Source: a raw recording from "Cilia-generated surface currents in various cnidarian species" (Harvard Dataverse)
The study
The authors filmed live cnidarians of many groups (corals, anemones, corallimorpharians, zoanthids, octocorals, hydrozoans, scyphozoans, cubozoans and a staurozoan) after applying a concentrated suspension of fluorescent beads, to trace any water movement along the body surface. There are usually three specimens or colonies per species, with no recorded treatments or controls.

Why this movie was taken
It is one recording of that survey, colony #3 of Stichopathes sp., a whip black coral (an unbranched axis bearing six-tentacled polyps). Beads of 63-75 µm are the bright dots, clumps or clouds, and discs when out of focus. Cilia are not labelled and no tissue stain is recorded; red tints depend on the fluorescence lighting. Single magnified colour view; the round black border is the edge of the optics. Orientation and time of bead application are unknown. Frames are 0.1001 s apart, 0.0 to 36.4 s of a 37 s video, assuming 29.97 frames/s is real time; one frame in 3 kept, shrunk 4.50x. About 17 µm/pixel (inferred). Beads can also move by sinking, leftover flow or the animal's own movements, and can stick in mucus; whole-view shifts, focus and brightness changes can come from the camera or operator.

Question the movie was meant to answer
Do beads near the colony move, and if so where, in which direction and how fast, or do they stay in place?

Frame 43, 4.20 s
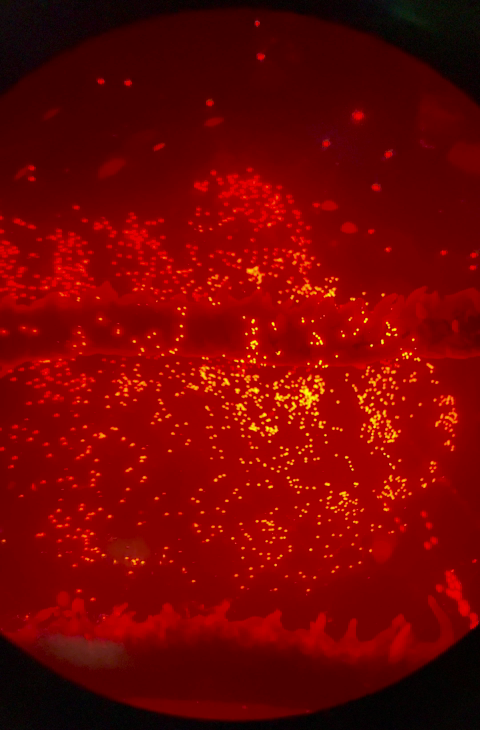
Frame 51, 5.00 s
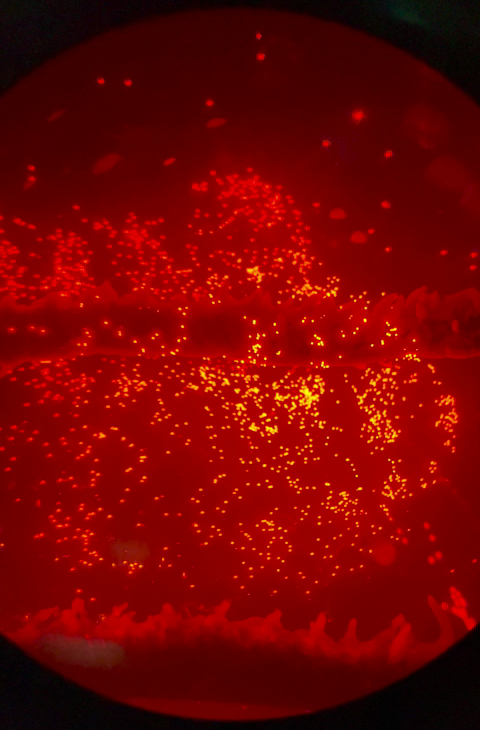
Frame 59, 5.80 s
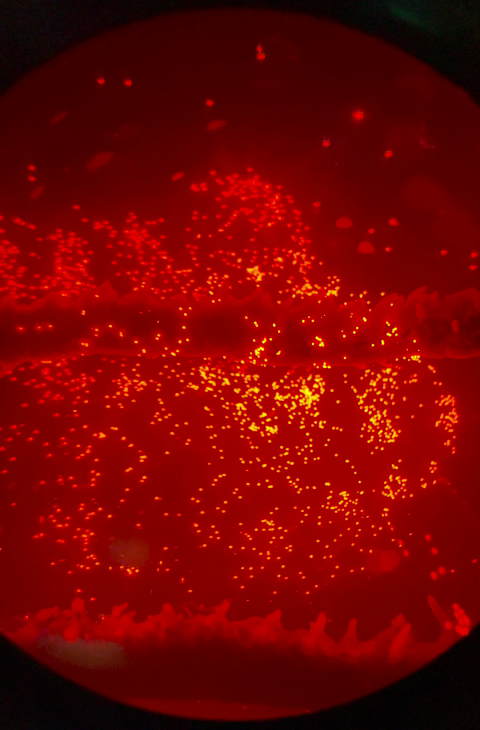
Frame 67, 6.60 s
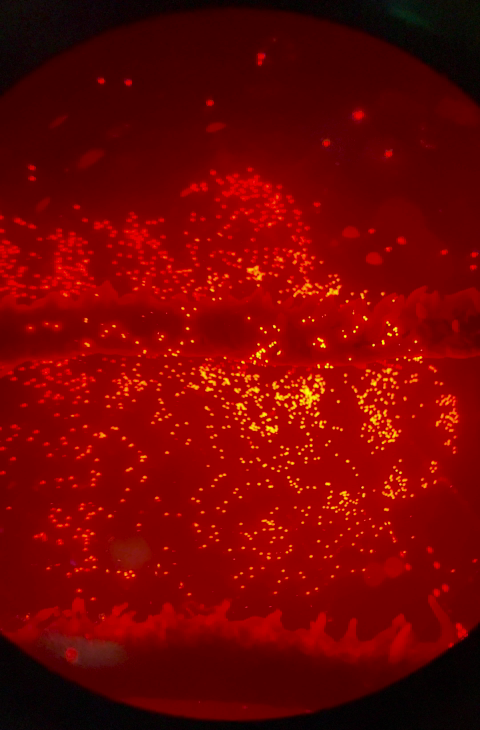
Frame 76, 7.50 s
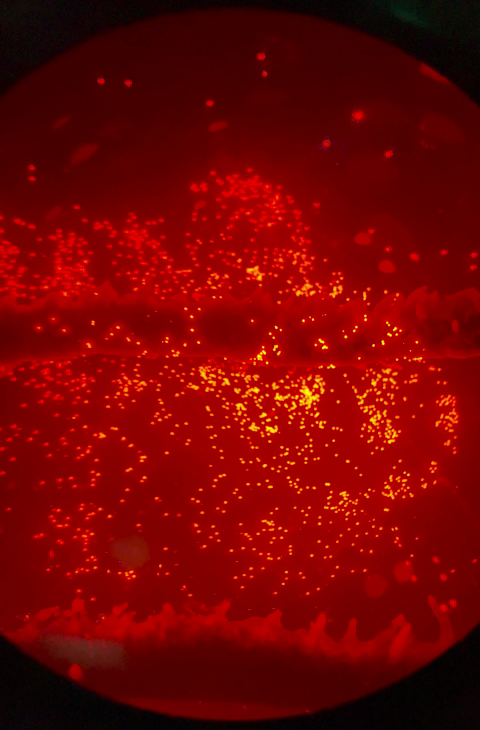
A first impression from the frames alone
Neighbouring beads part: some climb toward the tentacles, others run to the smooth margin. Seen: from about 5 s, and most clearly at 10-24 s, sharp beads on the polyp side turn toward the tentacles at about 0.1 mm/s or less. Others at mid-body slant to the smooth margin at up to about 0.2 mm/s. Blurred loose beads cross the same fringe in the direction opposite to the climbers. Established: published ciliary flow on this genus spreads from the mouth toward the tentacles and is strong on the polyp-free side (cited in the notes). Inference: there may be a dividing line on each polyp that separates a tentacle route from a cleaning route. Whether it separates by position alone or also by particle type cannot be told with one bead size.

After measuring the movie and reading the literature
Beads on whip coral part two ways
On two colonies of a living whip black coral, some beads on the body side climb to the tentacles while neighbours run to the smooth edge, and which way a bead goes depends on both how high it lies and where along the whip it is.

Three tests this claim needs are missing or went against it. Cilia were never arrested, depth was not resolved, and the split could not be shown in colony 1: START height predicted direction no better than shuffling in either take.

What is seen is still real. In colony 3, 43 tracks climb toward the tentacles (median 28 um/s) and 67 go to the smooth margin (median 43, up to 197) in a steady view. The split begins before 5 s. Where a bead starts predicts where it goes: accuracy 0.72 in this movie, just above the best of 500 shuffles (0.69), and 0.88 in colony 2 against 0.65. So it is measured in 2 of 3 colonies. Earlier figures using mean height were partly circular.

The divide is not a single straight line. At one height beads go down along some stretches and up along others. In colony 2 this alternates; in the main movie it is mostly left against right. No registration to polyps could be shown.

Three ordinary causes remain in play. Beads are slightly heavy and may roll off a cylinder's crest. Alternating directions, turns repeated at one place (9 tracks at s 314-317 in colony 2) and bulges toward the polyps argue against that alone. But those turns lie on the upper half already, and only 7 bulging tracks in two movies cross mid-height and return. Wash runs toward the margin side in both colonies, so it may drive part of that route but not the climbers. Depth is open. Ciliary flow is the best inference, supported by cilia and near-surface flow published for this genus.

The low route is leaky. Four of 142 low starters ended high, on smooth slow paths, so they are real exceptions. Of 34 that ran at least 0.85 mm along the whip, one was recruited. Most low starters began near the margin, and the views last half a minute.

The source paper, PMC13111671, already reports the main pattern: stalk currents branching to mouths and tentacles of every polyp. PMC13319206 describes related flow. What may be new is the measured divide and the fate of low beads, unless the FTLE map in Fig. 7, which could not be viewed, shows it. A cleaning route and sorting by particle type are untested.

Next: the same whip filmed before and after cilia arrest, rolled so that gravity and crest no longer coincide, with depth-resolved tracks.

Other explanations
1. Beads rolling off both sides of a cylinder. Beads are 1.09 g/cm3 and may sink up to 1 cm/min, comparable with the speeds seen, and the divide lies near mid-body. Against: direction at one height alternates along colony 2, and a few beads rise past mid-height and come back. In the main movie the change is mostly left half against right half, which tilt or curvature of the body could also give. Sole cause 0.1; contributor 0.35.
2. Leftover wash. Loose beads in colonies 2 and 3 drift along and toward the margin side, so wash may drive part of the margin route; it cannot drive climbers. In colony 1 (RFP take) the stream, +1.8 px/s, opposes loose beads, -5.7 px/s. Sole cause 0.04.
3. Two depths in sheared water. Similar sharpness of the groups (LoG 67 and 82) is weak evidence against. About 0.1, and not tested.
4. Camera drift or tracking errors as the whole cause: under 0.01 (shuffles).
5. Sorting by particle type: cannot be run with one bead size.

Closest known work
Nearest: PMC13111671 (source paper, opened in parts). Same: stalk stream with branches to mouths and tentacles in this genus. Left as new: measured heights and fates of the two groups in two colonies, and only if its unseen figures do not show them.
PMC13319206 (opened in parts): same genus; flow up to the mouth and then laterally to the tentacles, strong apical flow on the polyp-free side, near-surface speed averaging 341 um/s. No split of beads between tentacle and margin routes in the passages read.
Fungia in PMC13111671: beads go both toward and away from the mouth in different domains, the same kind of division on another body plan.
PMC7200650 (search entry only, not opened): vortices in Porites. Bouderlique et al. on reef corals, cited there for feeding zones, was not found.

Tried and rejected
One straight dividing line: rejected, direction at a given height depends on axial position. Repeat in colony 1: not found by measurement; my earlier '3 of 3' was too generous. Mean-height accuracies (0.87, 0.96) are partly circular and replaced by START height. 'Linking errors' as the reason for low-to-high exceptions: rejected. Onset at 5 s: most climbers are earlier. Line registered to polyps: fringe peaks too irregular (13-65 px). Cleaning and particle sorting: no test possible here.
Could processing produce it? Keeping 1 frame in 3 and shrinking 4.5x gives steps of about 1 px at the fastest typical speeds, so linking is not pushed, but crowded beads can swap. Fragmented tracks can count one bead more than once, and the shuffles treat tracks as independent. The 2D projection hides depth and foreshortens motion on a curved body. The margin in the main movie bows by several px against the straight reference line. Track maps combine time. Half-minute excerpts cannot show later recruitment.

